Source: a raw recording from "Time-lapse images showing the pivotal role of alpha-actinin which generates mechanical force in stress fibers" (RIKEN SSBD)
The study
The authors compare mouse C2C12 myoblasts expressing an shRNA against all four isoforms of the actin crosslinker alpha-actinin (a knockdown) with cells expressing a non-targeting shRNA. The collection holds confocal time-lapse of stress fibers, FRAP of GFP-actin, and phase-contrast migration movies on fibronectin-coated glass or soft gel.

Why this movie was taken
It is one of several control recordings for the single-cell migration assay. Non-targeting shRNA cells were seeded sparsely on a fibronectin-coated 2.3 kPa polyacrylamide gel and grown overnight. Grey is phase contrast (37 C, 5% CO2); there is no fluorescence. Single panel, 0.441 µm per pixel, field 353 x 265 µm; 25 frames, 10 min apart, 0 to 240 min. No stimulus or drug is recorded. Seven focal planes 2 µm apart were taken; one is shown per frame, and the chosen plane changes at frame 6 (50 min), so a step in focus or halo there comes from processing. Contrast is fixed, the brightest halos can clip, and drift is not corrected. Whole-field brightness changes are probably instrumental; stationary blurred rings or shading are probably out-of-focus material or optics.

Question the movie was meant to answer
How do control cells on a soft gel change shape and position over four hours, as a reference for knockdown cells?

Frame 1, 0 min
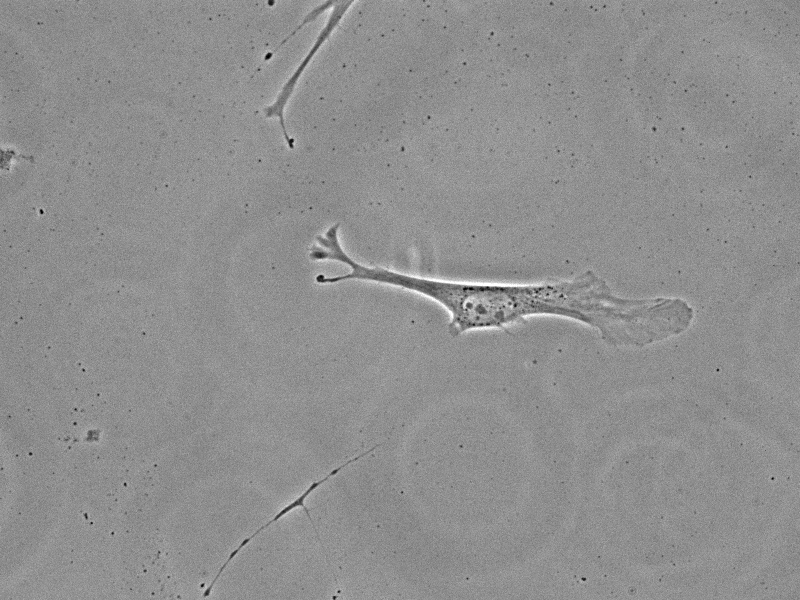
The central myoblast is polarized and probably poised to crawl: it has spread a thin, broad lamella about 55 µm long at one end, while the other end tapers into a narrow tail with several small feet. In migrating cells generally, actin polymerization pushes the front out, integrins grip the fibronectin, and myosin II pulling on actin bundles draws the body forward and peels off the rear. Alpha-actinin crosslinks those bundles and helps couple them to adhesions. This control cell should keep it, so its movements set the baseline for the knockdown on a gel soft enough to yield under traction.

The cell is about 170 µm long. Its nucleus, with dark nucleoli, sits in the thicker body among phase-dense granules that are probably vesicles or lipid droplets. The concave, bright-haloed sides between the attached ends suggest a cortex under tension, and the forked tail suggests several adhesions still hold the rear. One frame cannot show which way the cell is going, so the flat lamella as leading edge is an inference from shape.

A second cell reaches in from the edge of the field with a slender, forked process. The beaded, branched thread below has no visible nucleus, so it may be a remnant left by a cell that moved on, or a very thin process.

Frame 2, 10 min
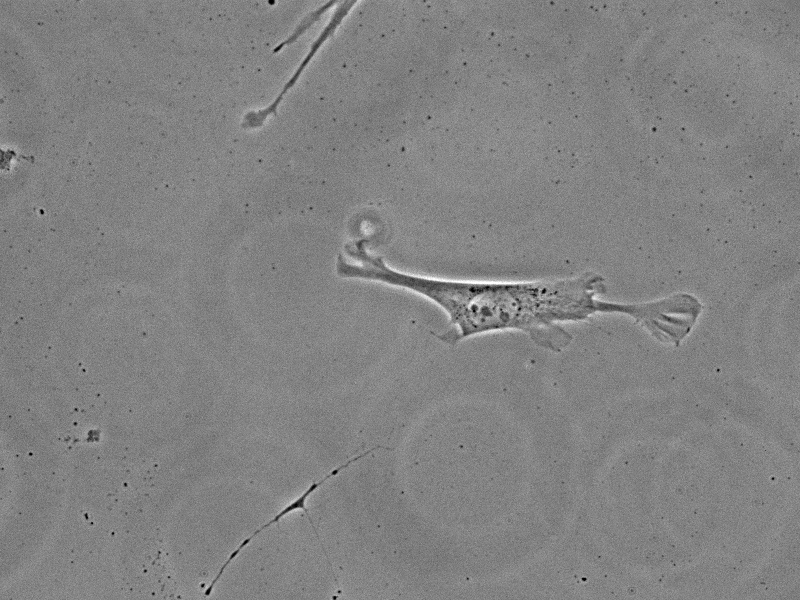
The rear of the myoblast is letting go of the gel, while its front keeps its far grip but loses the lamella behind it. The tail end has drawn in by about 13 µm and its spread feet have merged or curled up. Probably some adhesions failed under myosin II tension. The out-of-focus disc beside the tail could be a foot or bleb lifted off the gel, or floating debris.

The front has edged out about 4 µm, but the broad sheet has narrowed to a stalk ending in a ribbed fan. Its distal adhesions apparently held while the lamella between them and the body withdrew. The ribs may be folds or actin bundles. New thin flaps have spread along the lower flank, so protrusion is not confined to the front. The nucleus has shifted only about 3 µm frontward, which supports the inferred polarity without yet showing sustained travel.

The neighbour has withdrawn one branch and pushed another outward, ending in a swollen foot. The beaded thread barely changes.

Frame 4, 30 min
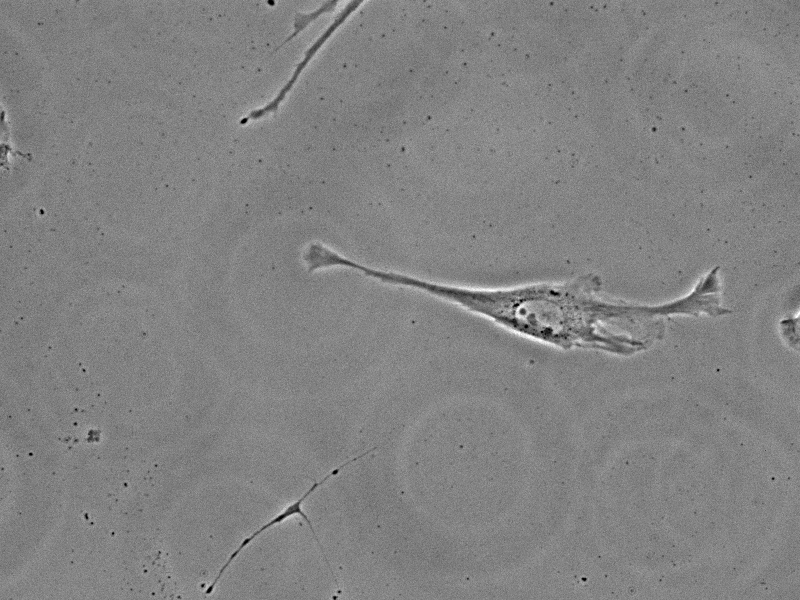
The myoblast is now stretching in both directions while its body moves frontward. The nucleus advances about 20 µm, somewhat faster in the second ten minutes, and the front tip gains about 13 µm. The tail does not follow: its separate feet give way to a single fan that reaches about 16 µm farther back, lengthening the cell to roughly 190 µm. So the rear release I described at 10 min was not lasting. The tail probably found new grip, and drag from both ends would explain its thinning.

The lower-flank flap swells into a broad, thin lobe, then becomes a sheet beside the front stalk, crossed by dark ribs, while the rearward corner flap withdraws. Actin-driven protrusion is probably refilling the front as contraction pulls the body into it. The front fan now ends in two points with a concave edge between them, probably anchored at the corners.

The disc is gone, and a similar ringed body appeared briefly away from the cell, favouring debris. The neighbour's foot advanced, then withdrew without net gain.

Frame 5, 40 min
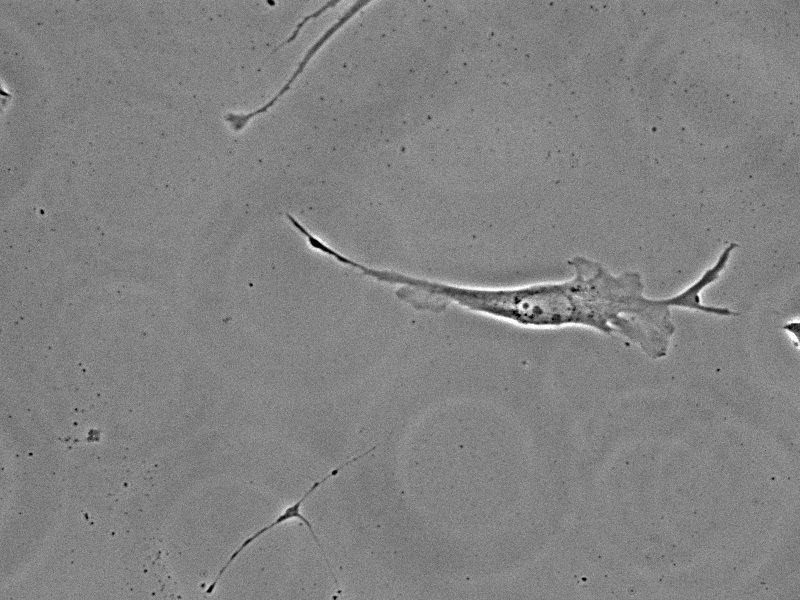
The myoblast has slowed its body and is investing in protrusion: the nucleus shifts only about 3 µm frontward and 4 µm sideways, after the faster advance before, while thin lamella spreads on both sides of the front stalk. The lower sheet reaches farther out as its dark ribs largely fade, and a new ragged sheet opens on the upper flank. Actin polymerization is probably rebuilding a broad front near the body, perhaps before the next pull.

The old front fan has lost the web between its corners, leaving a fork. The web drew back about 9 µm, while one tip advanced about 13 µm and the other barely moved, so the tips probably still grip the fibronectin. Ahead of them, a process of another cell that reached into the field at 30 min collapses from a ruffled lobe to a dense spike about 20 µm from the nearer tip, with no contact visible.

The tail has not released. Its fan collapsed into a thin, phase-dense spike reaching about 18 µm farther out, bringing the cell to roughly 200 µm. A thin flap also spreads from the tail's side, so front-rear polarity is incomplete.

The neighbour's foot advances about 6 µm and fans out, as its second branch narrows.

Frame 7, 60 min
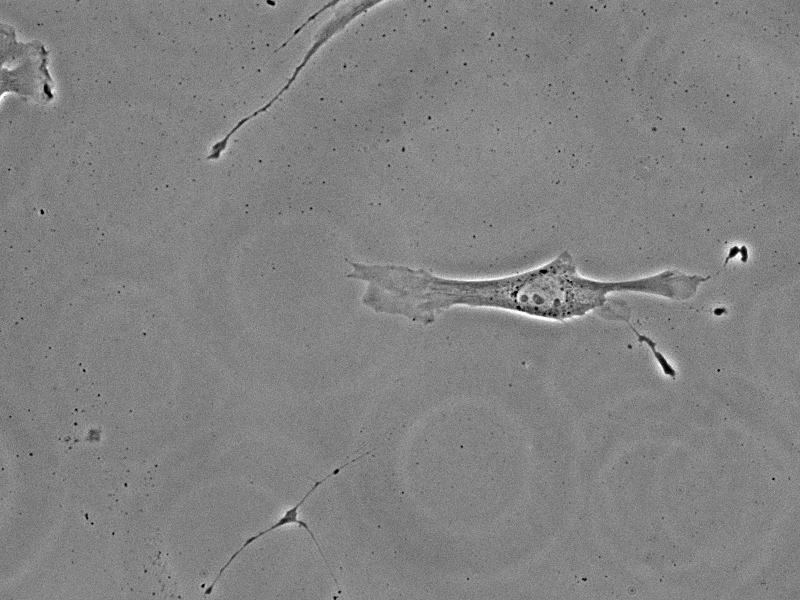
The myoblast has lost its forked front, leaving the gripping tips behind, and is spreading at the former tail, so its polarity is now bipolar. By 50 min the fork stalk has withdrawn, and two dense fragments sit near the tips' old positions; they shrink into clumps by 60 min. The tips outlasted the stalk, which supports strong grip there, but complete severing is not shown: a fine thread from the upper fragment ends within about 4 µm of the cell at 50 min and runs as beads to the new process at 60 min, and a fainter beaded line leads in from the other. Thin tethers probably remained. The lower sheet collapses into a thick spike, now joined to the cell by only a thread. That collapse argues against the lasting broad front I suggested at 40 min. A rounded lobe above it ruffles, then extends about 16 µm into a new stalk and fan.

The tail tip withdraws about 34 µm, mostly in the first ten minutes, while the side flap grows into a broad lamella. Held between two ends, the nucleus gains nothing frontward on balance and shifts about 5 µm sideways.

The shed-looking pieces make a cell remnant more plausible for the beaded thread. The neighbour's foot advances about 18 µm, and another cell's lamella enters the field.

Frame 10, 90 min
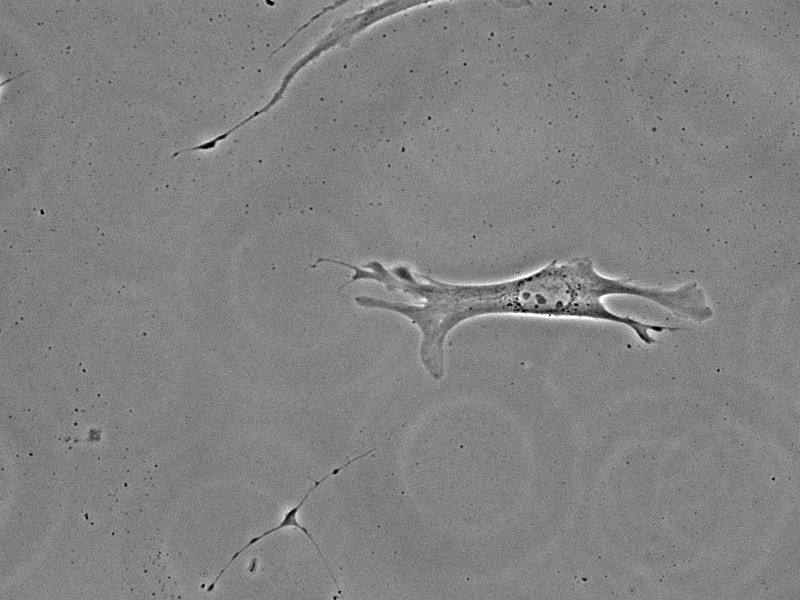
The myoblast is dividing both ends into competing branches, so its pulls largely cancel: the nucleus drifts about 3 µm frontward by 80 min and then back, ending within about 1 µm of where it was. At the former tail, the lamella splits between its attached points into three arms with concave, probably tension-bearing edges between them. One collapses into a ragged thread by 90 min even as its tip reaches farther out. A side arm ends about 25 µm beyond the old margin, but in stages: it pushes out by 70 min, is displaced about 10 µm tailward without reaching farther by 80 min, then lengthens about 9 µm.

The front rebuilds faster. By 70 min its dense spike is gone, probably drawn into a lower lobe, which then narrows and forks. The stalk thickens, bends to the upper fragment's position, withdraws, and gives way to a smooth fan. Each fragment vanishes as a process reaches it, and at 70 min a fine thread still runs from the remaining fragment to the front. Recapture along tethers is therefore the likeliest reading, though floating away remains possible.

The neighbour's process advances about 17 µm and its shaft widens. The edge cell briefly enters farther, curls its feet, and has almost entirely withdrawn by 80 min.

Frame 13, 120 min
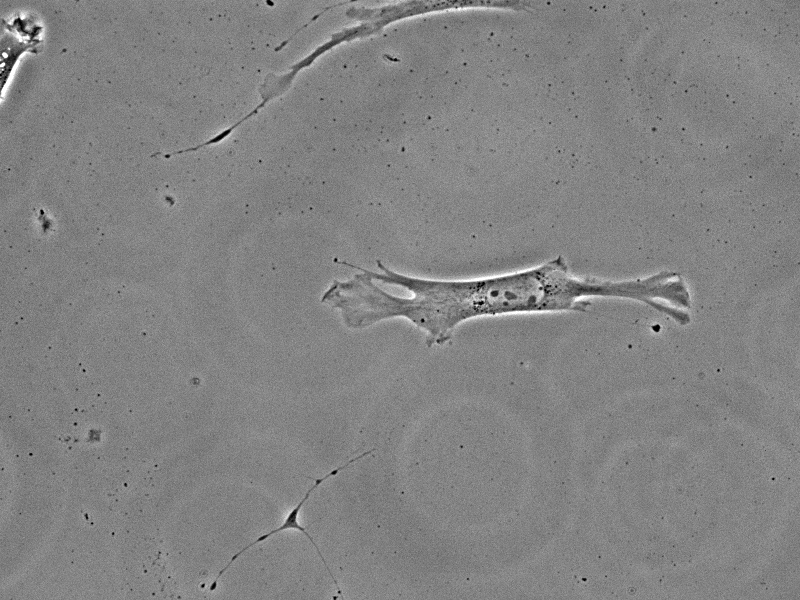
The stalemate breaks: the myoblast reverses, drawing its body toward the former tail. The nucleus moves about 13 µm that way, about half of it between 100 and 110 min, as front grip fails. The front's lower branch thins to a strand, and its swelling is left behind as a dense clump by 110 min. A barely resolved thread still runs from the body to the clump at 110 and 120 min, so the branch has drained and thinned to a tether rather than been cut. The upper fan narrows to a stalk with a dense knob, then pulls back about 10 µm and re-spreads as a fork, so the old front still protrudes.

At the former tail, the middle arm broadens into a lamella reaching about 15 µm farther. The side arm extends and spreads, then collapses to a ragged stub, while the upper thread stays taut but its tip slides about 10 µm cellward. Myosin II tension is probably now winning against the weaker end.

The neighbour's tip gains about 9 µm, and a thin lobe appears progressively closer to it, perhaps a travelling protrusion wave. A cell with a ragged, ruffled front enters where the edge cell withdrew at 80 min, and may be the same one. In the beaded thread, one swelling slides about 7 µm toward the node.

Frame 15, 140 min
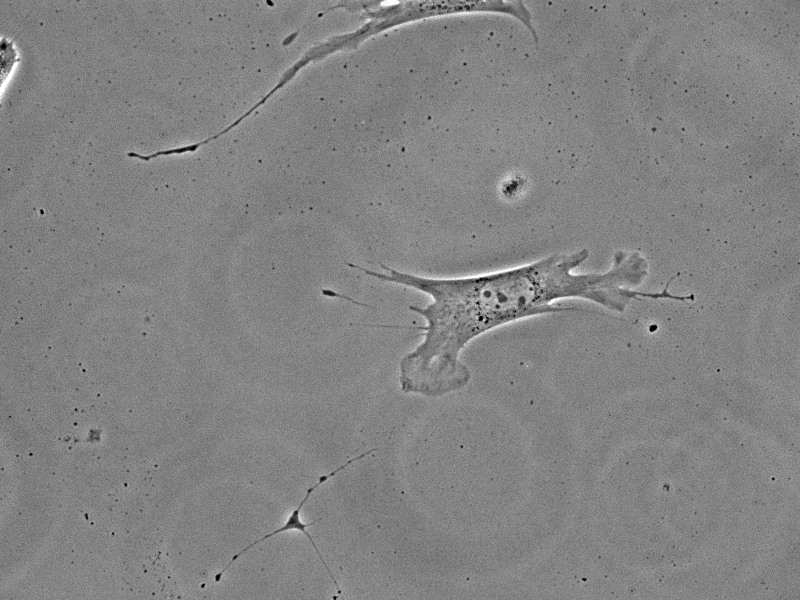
The myoblast is turning sideways: it abandons the middle arm I took at 120 min for its new leading lamella and builds a front from the side arm, whose collapse was only temporary. That stub pushes out a rounded lobe, advancing about 9 µm and then 12 µm as it widens to roughly 30 µm. The middle arm first splits into ribbed fingers, then between 130 and 140 min its edge recoils about 50 µm. A dense fragment stays at its old tip, trailing a thread that fades about 16 µm short of the cell, while a second fine fiber still joins the recoiled edge to another finger's old tip. Adhesions have again outlasted the process; the clump left at the old front keeps a thin strand to the body, so a finer tether here is plausible too.

The nucleus shifts only about 4 µm toward the former tail, so losing that anchor has not yet sent the body back. The old front reorganizes too: its fan collapses into a spike that overshoots and withdraws, while a sheet refills behind it. Actin assembly is probably switching between sites faster than the body can follow.

The neighbour's tip advances about 10 µm, all of it after 130 min, and its other end sends out a curved, tapering process. The edge cell enters farther, then withdraws.

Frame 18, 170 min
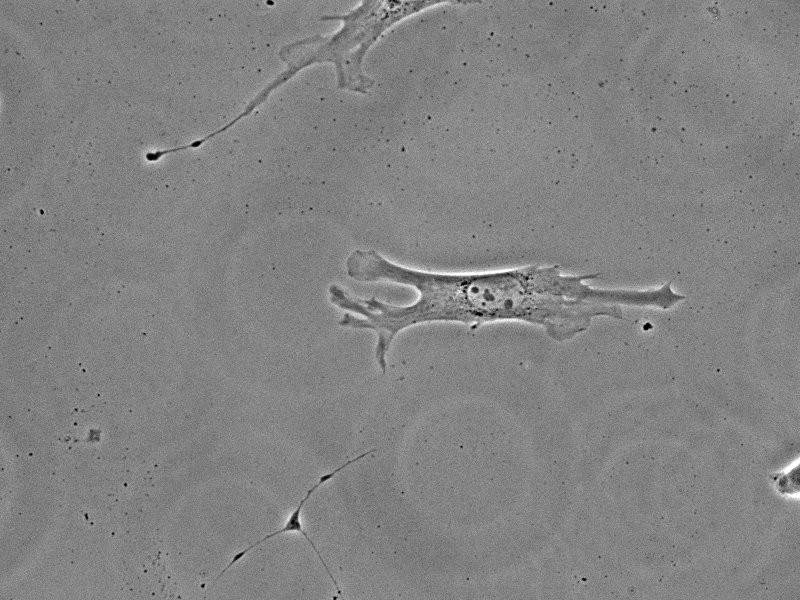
The myoblast gives up its turn and straightens along its original axis, so the new front I proposed at 140 min did not last. The side arm narrows, swings toward the middle arm's stub and merges with it by 160 min, then splits into fingers and a spike. The fragment left at the tail was not cut off: at 150 min a continuous thread joins it to a small lobe of the cell. The sheet advances beside that line almost to the fragment by 160 min, and a finger then replaces it, so the tether probably marks the route for regrowth. The upper thread fills into a paddle near its old tip, and the old front rebuilds a stalk almost to its former spike. Surviving adhesions probably guide this refilling. With both ends gripping, the nucleus moves only about 6 µm toward the former tail, mostly early, and by 170 min has begun to turn.

The neighbour's tip beads and withdraws about 8 µm, while its body enters farther and opens lamellae behind. A third cell pushes in at the edge facing the old front by 160 min. In the beaded thread, the end swelling slides about 13 µm inward, showing that its contents remain mobile, whether by active transport or passive membrane tension.

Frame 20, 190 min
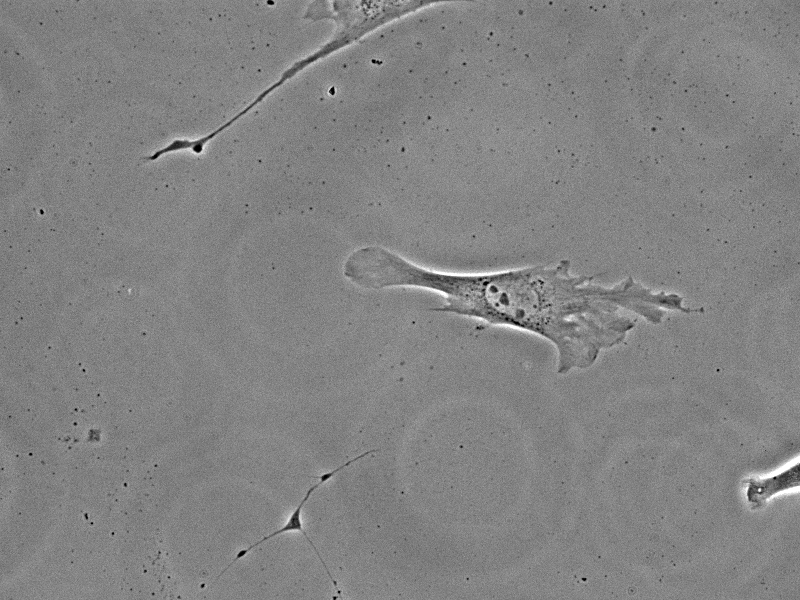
The myoblast resolves its tug-of-war by giving up one rear arm and rebuilding a broad lamella at its original front, becoming polarized again. At the former tail, the side arm's fingers gather by 180 min into a thin, dense strand with a knobbed tip. By 190 min the strand has recoiled about 40 µm to a short spike, probably because myosin II tension overcame its last grip. The neighbouring paddle keeps its place as a rounded lobe, now the main rear anchor. The nucleus shifts about 7 µm frontward, mostly after 180 min, as expected when rearward pull weakens, and turns about 19° toward the growing lower sheet.

Spreading at the front begins before that release: the lower sheet reaches the left-behind clump by 180 min, then its corner extends sideways, about 14 µm overall. The stalk flattens into a ragged plate. The clump, which had kept a thread to the cell, shifts about 6 µm cellward, then vanishes as the sheet's edge covers its site; recapture is likely, though it could have floated off.

The neighbour's tip withdraws about 16 µm and re-extends as its side flaps collapse. The cell that entered by 160 min at the edge facing the front, a different one from the earlier edge cell, advances about 12 µm.

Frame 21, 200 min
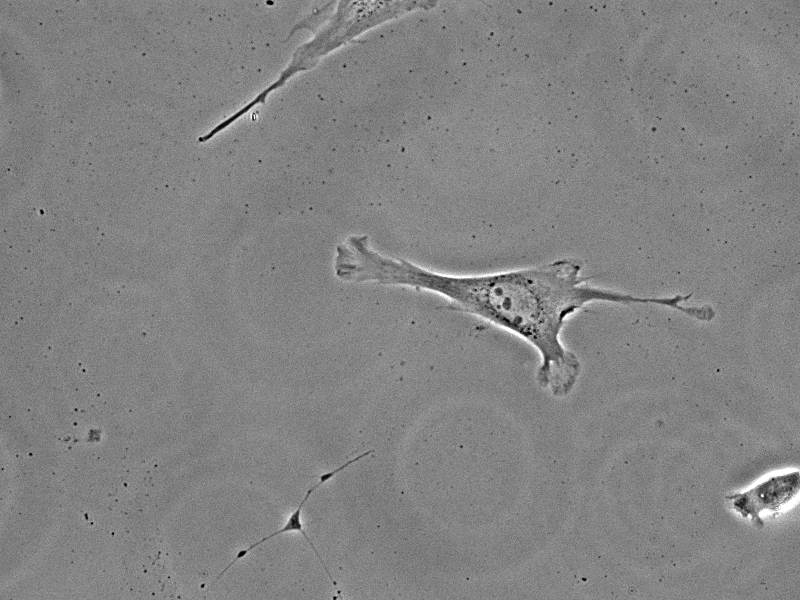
The myoblast loses the broad front I described at 190 min and splits it into two separate grips. The sheet between stalk and lower corner withdraws to a deep concave edge, where a dark, thick rim suggests membrane and actin folded up as it collapsed. The corner holds and spreads into a rounded lobe about 11 µm farther out, while the plate thins to a strand whose small terminal paddle gains about 5 µm. Adhesions at these points probably resist contraction while the weakly attached web between them gives way, though reduced actin assembly could also shrink it.

The rear paddle becomes a ribbed, two-cornered fan and edges outward about 5 µm, so the rear is anchored rather than releasing. Pulled three ways, the nucleus shifts only about 2 µm, mainly toward the lower lobe, but keeps turning, by about 15° in these ten minutes: rotation now outpaces travel.

The neighbour's foot has detached: its tip recoils about 28 µm into a straight, dense process as the shaft's base widens. The edge cell's thick body enters about 9 µm farther behind a ragged tip.

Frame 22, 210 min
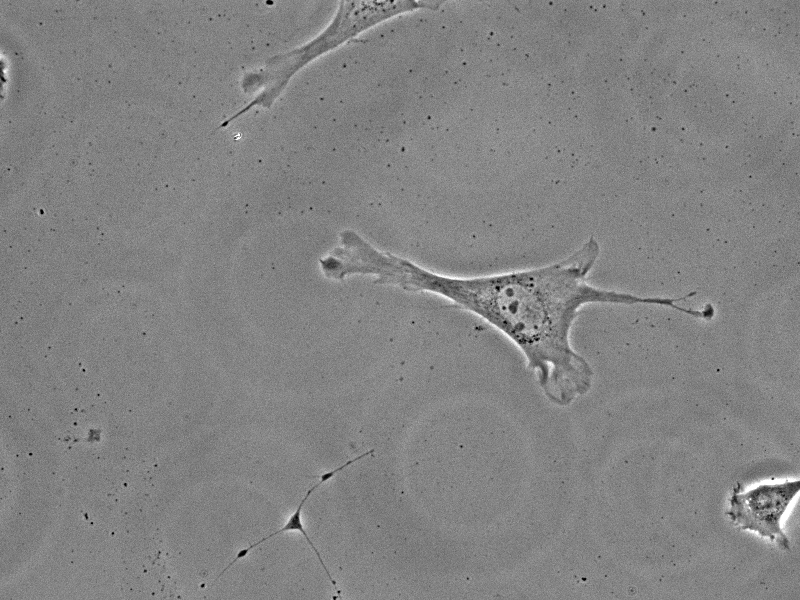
The myoblast is shifting its investment from the thin front stalk to broad lamellae at the two corners near its body. The lower lobe reaches about 4 to 6 µm farther and widens to roughly 27 µm. On the opposite flank, the small folded ruffle opens into a pointed flap about 13 µm long. The dark rim between lobe and stalk flattens into a smooth edge about 5 µm farther out, so the collapse at 200 min was partly a temporary fold that has been reabsorbed or spread out again.

The stalk's paddle condenses into a dense knob without moving, which suggests its adhesion holds while actin assembly there wanes. The nucleus follows the new spreading by about 3 µm and keeps turning, but the rear fan also gains about 7 µm, so opposing pulls probably still limit travel.

The neighbour's tip withdraws about 10 µm more as a broad lamella advances along the old process. The edge cell loses much of its halo and roughly doubles its ragged front, so it is probably flattening and respreading.

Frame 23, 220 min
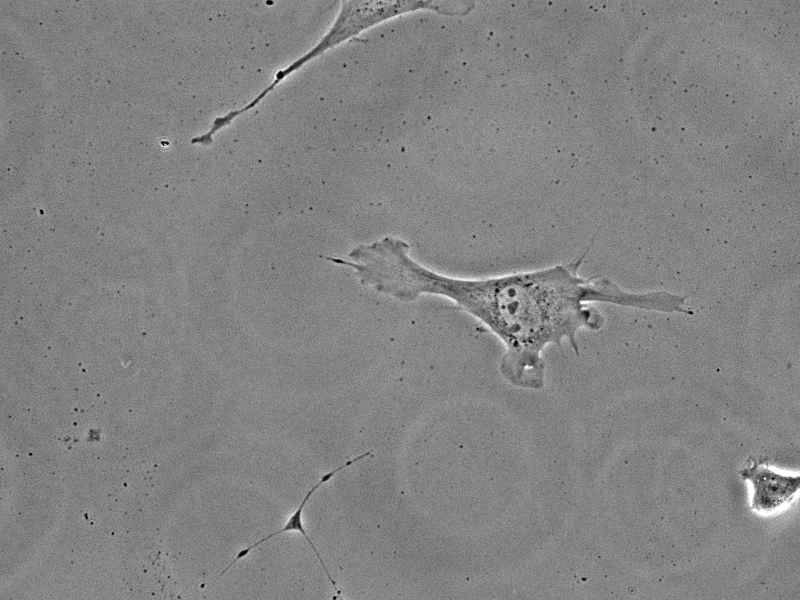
The myoblast gives up the two corner lamellae it was building at 210 min and widens both ends of its long axis instead, without extending either or moving its body. The upper flap shrinks to a thin spike and thread, probably a retraction fiber. The lower lobe reappears about 20 µm toward the rear; spikes along the newly exposed edge suggest withdrawal plus fresh spreading rather than a sheet sliding sideways.

The stalk fills into a plate roughly 9 µm wide while its tip withdraws about 8 µm, so the waning assembly and firm grip I inferred at 210 min did not last. A small folded lobe appears at its base. The rear fan's edge draws back about 13 µm, and lamella spreads behind a scalloped margin where the arm was narrow, nearly doubling its width there from about 14 to 25 µm. One corner stays out as a dense strand whose tip holds its old place, as if adhesion there outlasts the lamella. The nucleus turns about 10° without appreciable travel, probably because the pulls remain balanced.

The neighbour's lamella collapses as its process re-extends about 16 µm; its other end also spreads. The edge cell narrows its front and regains its halo, so its flattening was temporary.

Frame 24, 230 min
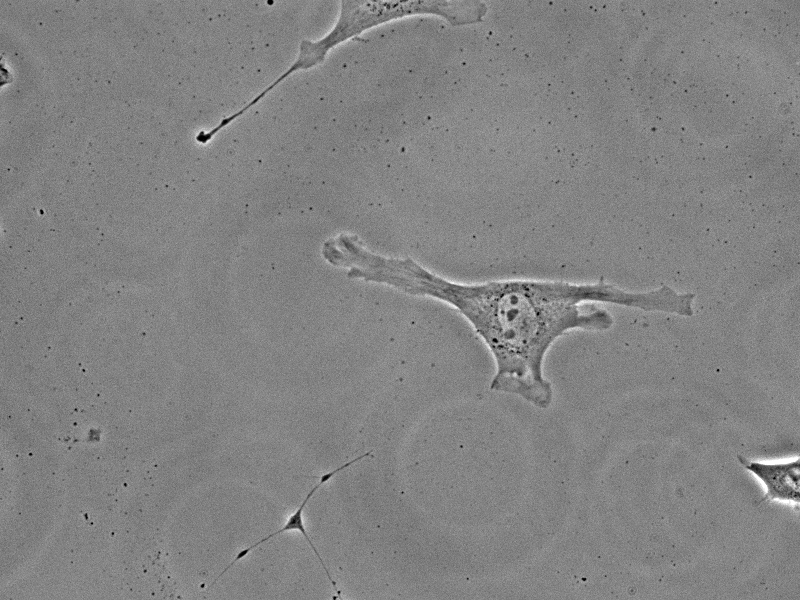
The myoblast is consolidating into three anchored arms, clearing weak edge between them while its body settles toward the lower flank. At the former tail, the fan narrows to a ribbed paddle that reaches about 13 µm farther, filling in to the dense strand's old tip. That supports a surviving adhesion there guiding new spreading. The lower lobe pushes out about 9 µm and ends in two corners, while the spikes beside it are absorbed into a smooth, concave edge.

The upper flap and its thread are gone, and that flank draws in about 8 µm to a straight margin. Dark streaks continuing into the front stalk are probably aligned actin bundles carrying tension. The stalk keeps its reach but its tip broadens between two corners, and the small folded lobe at its base becomes a short arm. The nucleus moves about 3 µm toward the lower lobe and turns roughly 14° more, suggesting unequal pulls but no sustained travel.

The neighbour's tip condenses to a knob nearly in place as a small lamella opens at its shaft base. The edge cell's ruffled front tapers to a spike.

